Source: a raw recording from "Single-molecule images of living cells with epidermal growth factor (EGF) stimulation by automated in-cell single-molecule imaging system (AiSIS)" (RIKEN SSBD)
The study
An automated microscope finds, focuses and films living cells in a 96-well plate. In the group's paper on this system, serum-starved CHO-K1 (Chinese hamster ovary) cells expressing human EGF receptor tagged with GFP (EGFR-GFP) received EGF (up to 60 nM) or mock solution from a robot.

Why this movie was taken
It is one of a plate series, one short movie per well from the inner 60 wells (33 available), collected to image receptors across many wells automatically. Well E10 is inferred from the file name. Its dose or mock status and the time since addition are unknown; 'AD' in the name may mean after addition. No addition is recorded during filming. Grey is EGFR-GFP in the basal membrane by TIRF, 488 nm (label and optics inferred). A spot may be one receptor, a cluster or unresolved neighbours. Single panel, 512 x 512 pixels, 0.072 µm per pixel (37 µm across); 100 consecutive frames, 33 ms apart, 0 to 3.3 s. Scaled to 8 bits (bright spots may be clipped), lightly smoothed, fixed contrast, no time binning or bleaching correction. Brightness cannot be compared between movies.

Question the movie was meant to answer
How are EGFR-GFP spots distributed on the basal membrane, and how do their positions, number and brightness behave over 3.3 s?

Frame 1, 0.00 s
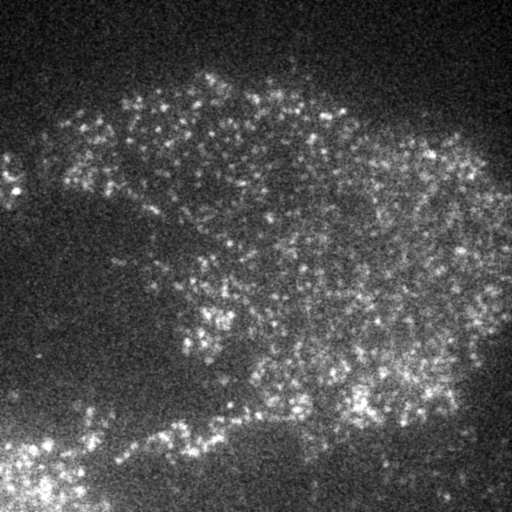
The EGF receptor (EGFR) crosses the plasma membrane once, binding EGF outside and carrying a tyrosine kinase inside. In other work, EGF stabilises receptor dimers, the kinases phosphorylate partner tails, adaptors such as Grb2 dock there, and active receptors slow, cluster and enter clathrin-coated pits. Parental CHO-K1 cells have little or no EGFR of their own, so nearly all receptors here should be the tagged human form. TIRF reports those in the membrane against the glass, and 3.3 s of filming tests how far they move and how long their spots last, too short to follow the full path to endocytosis.

One cell spreads a broad, curved footprint, with a narrow spot-lined extension reaching toward a neighbour that is densely loaded with EGFR-GFP. The receptors already form hundreds of puncta of unequal brightness. Spots stand apart in the thinly populated upper lobe, whereas they crowd into bright patches near the lower margin and along the extension. Closer adhesion, overlapping membrane or real receptor clustering could each produce those patches. The haze between puncta probably comes from crowded or fast-moving receptors, plus some fluorescence from deeper in the cell. Clusters alone cannot show whether EGF is bound, because unliganded EGFR also forms dimers and clusters.

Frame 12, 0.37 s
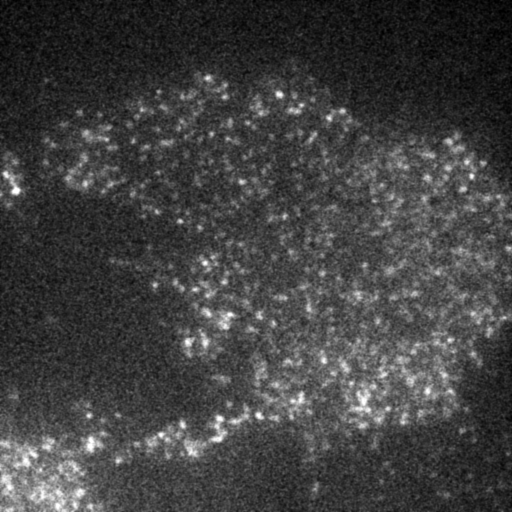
EGFR splits into sites that hold and receptors that move on, within a membrane whose larger layout hardly changes. Across the broad interior, nearly half of the brighter puncta still have a bright spot within about 0.2 µm of their starting position after 0.37 s, against about one in twenty expected by chance, while the rest can no longer be matched. The footprint and the narrow extension keep their outline. Lateral diffusion is the likeliest cause of the turnover: EGFR-eGFP in unstimulated CHO cells diffuses at about 0.11 µm²/s (PMC6650801), so a mobile receptor would wander roughly 0.4 µm in this time. GFP blinking, bleaching and chance overlap must add to it. The puncta that hold are probably slow or trapped receptors, or sites that receptors keep revisiting.

Receptor-rich sites keep their pattern better still. The lower-margin patch, the inner-edge cluster and several spots along the extension stay in place, as does the brightest spot in the small membrane fragment at the far edge. Receptors there may be confined, or mobile ones may keep passing through membrane held close to the glass. Both cells dim slightly, which suggests bleaching under continuous illumination; endocytosis would be too slow to explain it.

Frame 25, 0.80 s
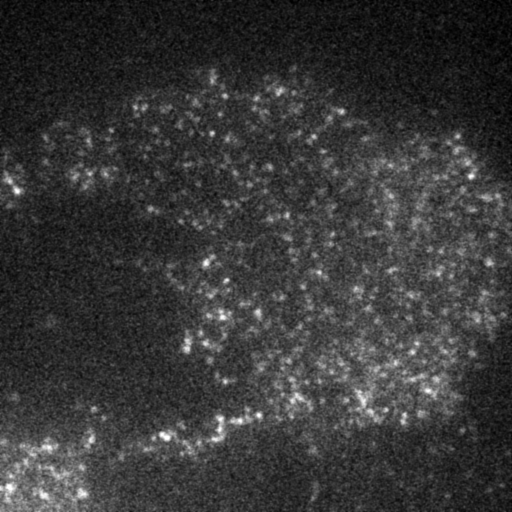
Some EGFR puncta now look confined, while most of the interior population keeps turning over. Near the inner edge, one punctum stays within a few tenths of a micrometre at every sampled moment, while a close companion is lost by about 0.60 s. Another site there fades and brightens in place. At the mobility assumed earlier, a receptor would typically wander about 0.4 µm over this interval, so holding still favours slow or trapped receptors, perhaps in clusters, adhesions or clathrin-coated pits. Repeated exchange at a fixed site could still contribute, particularly where brightness fluctuates. None of these alternatives requires bound EGF.

The lower-margin patch and the chain where the extension meets the cell also persist. Farther along the extension, one site brightens as a nearby patch weakens, which may be redistribution or changing overlap. Both cells dim further without retracting, continuing to favour GFP bleaching, although a slight focus shift could contribute.

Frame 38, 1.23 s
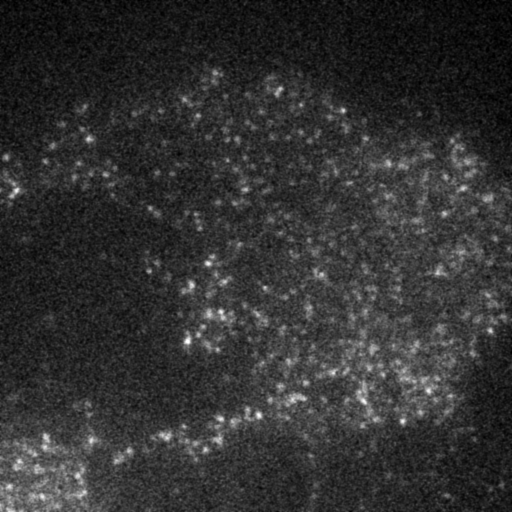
Some receptor sites deep in the basal membrane now prove nearly as stable as those at the margins: about a third of the brighter interior puncta from the start still have a bright spot in place after 1.23 s, well above chance. A punctum inward of the inner-edge cluster stays within roughly 0.1 to 0.2 µm, dips at 1.07 to 1.10 s, recovers by 1.13 s and weakens again at 1.23 s. Another, in the central sheet, fades and brightens again at essentially the same place. At the mobility assumed earlier, a free receptor would wander over 0.6 µm in the second or so that the first site has held, so confinement or repeated exchange at a fixed site fits better. The weakening could be GFP bleaching or blinking, or escape of a receptor; the recovery rules out bleaching alone.

Two elongated patches along the lower margin also hold position while their brightness shifts internally, as expected if a fixed membrane feature retains or exchanges EGFR. At the end of the extension facing the neighbour, a site brightens from about 0.93 s and has faded by 1.20 s, probably through brief receptor arrival or closer membrane contact. The diffuse signal keeps dimming while the footprint holds, still favouring bleaching.

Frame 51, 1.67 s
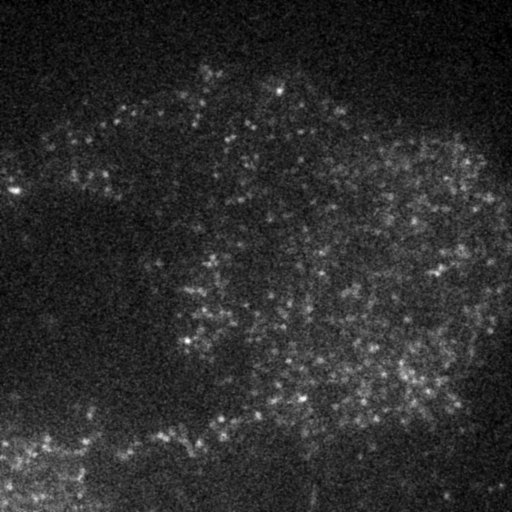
EGFR-GFP is being redistributed within its long-lived sites. In one lower-margin patch, about 1.5 µm of uneven signal gives way by 1.53 s to a compact bright punctum near its inward end, which remains through 1.67 s. Receptors may have gathered in a small trap, such as a cluster or a clathrin-coated pit, or a few may overlap by chance while their neighbours leave or bleach. Dimerisation could contribute, but without a calibrated intensity step, and with possible clipping, brightness cannot count receptors. The second elongated patch breaks into weaker puncta, so not every such patch holds its shape.

At the top margin, two weak neighbouring spots give way at 1.40 s to one bright punctum that stays, again suggesting capture and retention. The opposite happens deeper in the sheet: the punctum that weakened at 1.23 s recovers by 1.30 s, then loses over half its signal within about one frame at 1.43 s, as expected if one or a few GFPs bleach, blink off or leave. The outermost punctum of the inner-edge cluster barely moves while the rest of the cluster thins. With the footprint unchanged, that loss fits bleaching plus lateral escape better than retraction; internalisation of the whole group is unlikely this quickly.

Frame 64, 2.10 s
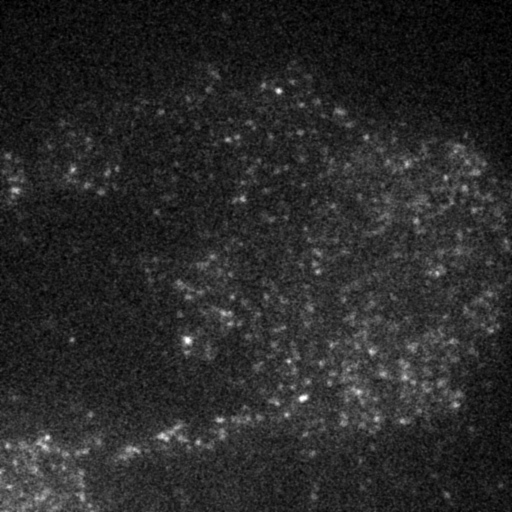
EGFR keeps turning over around a few sites that hold it firmly. The compact lower-margin punctum, first seen at 1.53 s, stays within about 0.1 µm through 2.10 s, as do the top-margin site and the outermost inner-edge punctum. The lower-margin and top-margin puncta both weaken near 1.97 s and recover in place. Chance overlap of mobile receptors now looks less likely than trapping or exchange at a fixed site; blinking or slight focus changes could explain the dip.

Elsewhere occupancy is briefer. Just inward of the inner edge, a bright punctum appears by 1.97 s, persists at 2.03 s and is nearly gone at 2.10 s, probably through brief capture and escape or through GFP photophysics. The spots lining the upper margin largely fade, most of them by about 1.87 s, and the right-hand elongated patch disperses. Meanwhile the extension stays populated, though its beads regroup, so local loss of signal need not mean retraction or endocytosis.

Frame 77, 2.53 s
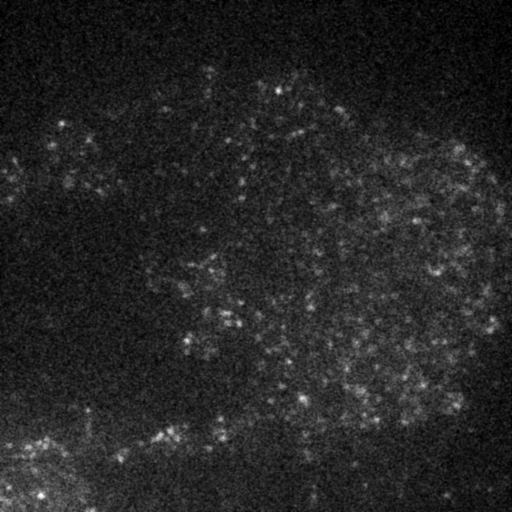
EGFR's long-lived sites dip and partly recover without changing position. The outermost inner-edge punctum stays bright through 2.33 s, drops to a low point at 2.43 s and regains much of its signal by 2.53 s; the compact lower-margin punctum weakens at 2.43 to 2.47 s and then partly recovers too. The top-margin site remains bright, so a focus change alone is unlikely. Partial loss in place suggests that each site held several EGFR-GFP molecules, and the rebound means that bleaching alone cannot explain it: GFP blinking, or escape followed by new arrival, must contribute. Wholesale endocytosis would more probably remove the entire spot, and clipping prevents counting the steps.

New sites brighten despite the general dimming. In the membrane fragment beyond the upper lobe, a formerly faint punctum strengthens by 2.33 s and persists, while the bright spot in the farther fragment fades. In the neighbour, a faintly occupied site brightens by about 2.3 s and stays bright. Local receptor capture is plausible, since bleaching cannot brighten a site, although GFP recovery or closer membrane contact could. The extension stays occupied, but its beads regroup and the chain joining it to the cell thins.

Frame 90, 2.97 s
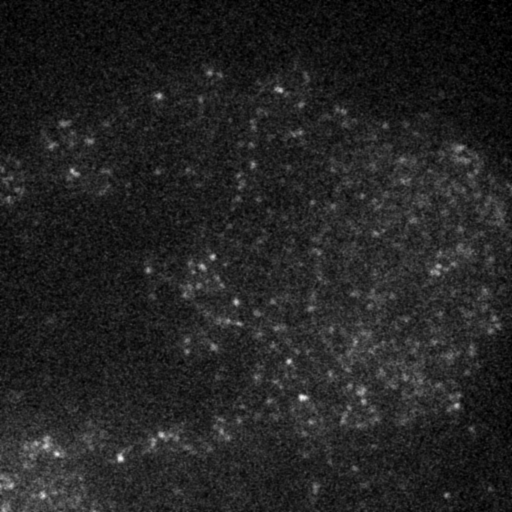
EGFR's stable sites now diverge: one keeps its signal while another, about 9 µm away, loses most of its own. The compact lower-margin punctum stays bright and in place throughout, and a weaker punctum nearly 3 µm inward of it persists too. The outermost inner-edge site, having recovered from its dip at 2.43 s, is bright through 2.70 s, resolves into two close spots by 2.73 s, then drops by 2.83 s and leaves both faint in place. Bleaching, blinking or escape could each explain this second fall, which unlike the first is not reversed by 2.97 s.

Receptor occupancy also shifts locally. One spot of the nearby inner-edge group dims sharply at 2.67 s, rebrightens at 2.77 s and is nearly gone by 2.90 s, when a spot about 0.9 µm away brightens and remains. A free receptor would wander only about 0.2 µm in 0.1 s at the mobility assumed earlier, so independent arrival and loss is likelier than a hop between the two. On the extension, the bead nearest the neighbour brightens progressively between 2.67 and 2.83 s and stays bright as the patch behind it thins, close to where a brief signal appeared at about 1 s. Repeated capture at that end is plausible, but the frames do not show receptors travelling to it. The footprint holds, so none of this requires retraction or endocytosis.

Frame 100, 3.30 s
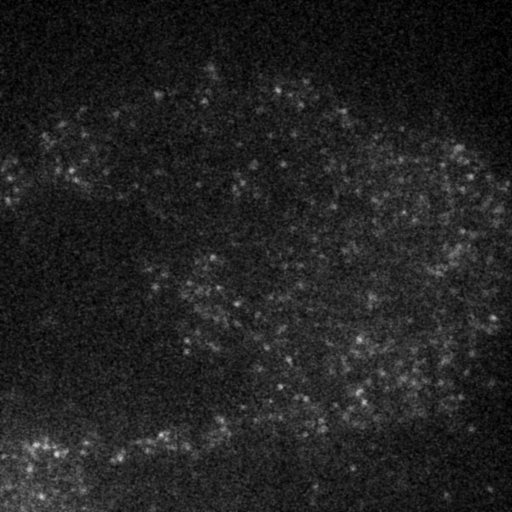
A long-lived EGFR site finally loses most of its signal in place. The compact lower-margin punctum drops by 3.03 s, partly recovers as an elongated or double spot by 3.17 to 3.20 s, and ends as two faint spots. Several receptors sharing a trap, then bleaching, blinking or dispersing, fits better than one-step internalisation. The fainter punctum nearly 3 µm inward fluctuates but is still in place, at a site occupied since the start, and one along the inner edge holds within about 0.2 µm.

About 4 µm farther into the receptor-rich region, one member of a close pair already visible at 2.97 s dims at about 3.03 to 3.07 s and rebrightens in place by 3.13 s, while its partner strengthens. Recovery at the same spot points to GFP blinking or receptor exchange there, not to receptors arriving from the fading site, which is too far away for diffusion in so short a time. The extension's end bead dims from about 3.2 s but is still visible at the end.

Over 3.3 s, EGFR thus combines mobile turnover with retention at scattered sites, while the footprint barely changes. Neither EGF binding nor endocytosis can be established.

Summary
EGFR moves by diffusion through the basal membrane and is held up at scattered sites. In other work, EGF promotes dimers, signalling and clathrin-mediated uptake, but those steps are not resolved here. At 0.00 s hundreds of puncta stand over a diffuse signal, sparse in the upper lobe and crowded at the lower margin and along the extension. By 0.37 s about half of the brighter interior puncta have left their starting positions, while nearly half still have a bright spot in place; about a third do at 1.23 s and a fifth at 3.30 s, against less than a tenth by chance. Some sites hold much longer: the outermost inner-edge site and a fainter one inward of the lower margin are occupied throughout, the top-margin site is bright from 1.40 s and still visible at 3.30 s, and a compact lower-margin punctum lasts from about 1.5 s until it weakens after 3.0 s. These sites fade, recover or split in place, suggesting several receptors sharing or exchanging at a trap. Some sites still brighten late, while both cells dim to less than half with an almost unchanged footprint. GFP bleaching is the likeliest main cause, with blinking, escape and slight focus drift possible contributors.

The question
The movie answers this partly. Distribution is clear: EGFR-GFP spots are uneven, densest along the lower margin, the extension and the neighbour (0.00 s). Positions are mixed: roughly half the brighter interior spots turn over by 0.37 s and about 60% by 0.80 s, while some sites stay fixed within about 0.1 µm for over a second (1.53 to 2.97 s). Visible spots become fewer and dimmer, those above a fixed height falling more than threefold by 2.53 s, although individual sites rebrighten. Spot number is not receptor number, since crowding, clipping and bleaching interfere, and a spot found in place need not be the same receptor. No diffusion constants or lifetimes were measured; in unstimulated CHO cells EGFR-eGFP diffuses at about 0.11 µm²/s, slowing after EGF (PMC6650801). EGF status is unknown and there is no comparison, so no response to EGF can be inferred. Retention is no evidence for it, because EGFR can aggregate in clathrin-coated pits without ligand (PMC4648588).

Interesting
1. Fixed sites lose and regain signal (lower-margin punctum, 1.97 and 2.43 s; inner-edge punctum, 2.43 s). They may be traps that exchange receptors, such as clathrin-coated pits or adhesions. Persistence is fairly certain, exchange is a guess, and GFP blinking could do the same. Test with two-colour TIRF using clathrin or paxillin markers, and sparse dye labelling to separate exchange from blinking.

2. The extension keeps a chain of beads that regroup, and its end is lit twice, at about 0.93 to 1.13 s and from 2.43 s, brightest at 2.83 to about 3.2 s. EGFR may collect where the extension touches glass, or where its membrane is folded. Occupancy is clear, the cause uncertain. Test with a membrane dye, interference reflection imaging and longer tracking.

3. The upper lobe's interior looks nearly empty by 3.30 s, keeping about a third of its signal, while the receptor-rich side keeps about 45% and its haze. Unequal starting density could explain the look but not the faster loss; uneven illumination or resupply from unbleached membrane might. Confidence is low. Test by comparing bleaching curves in fixed and living cells, and with local photobleaching recovery.

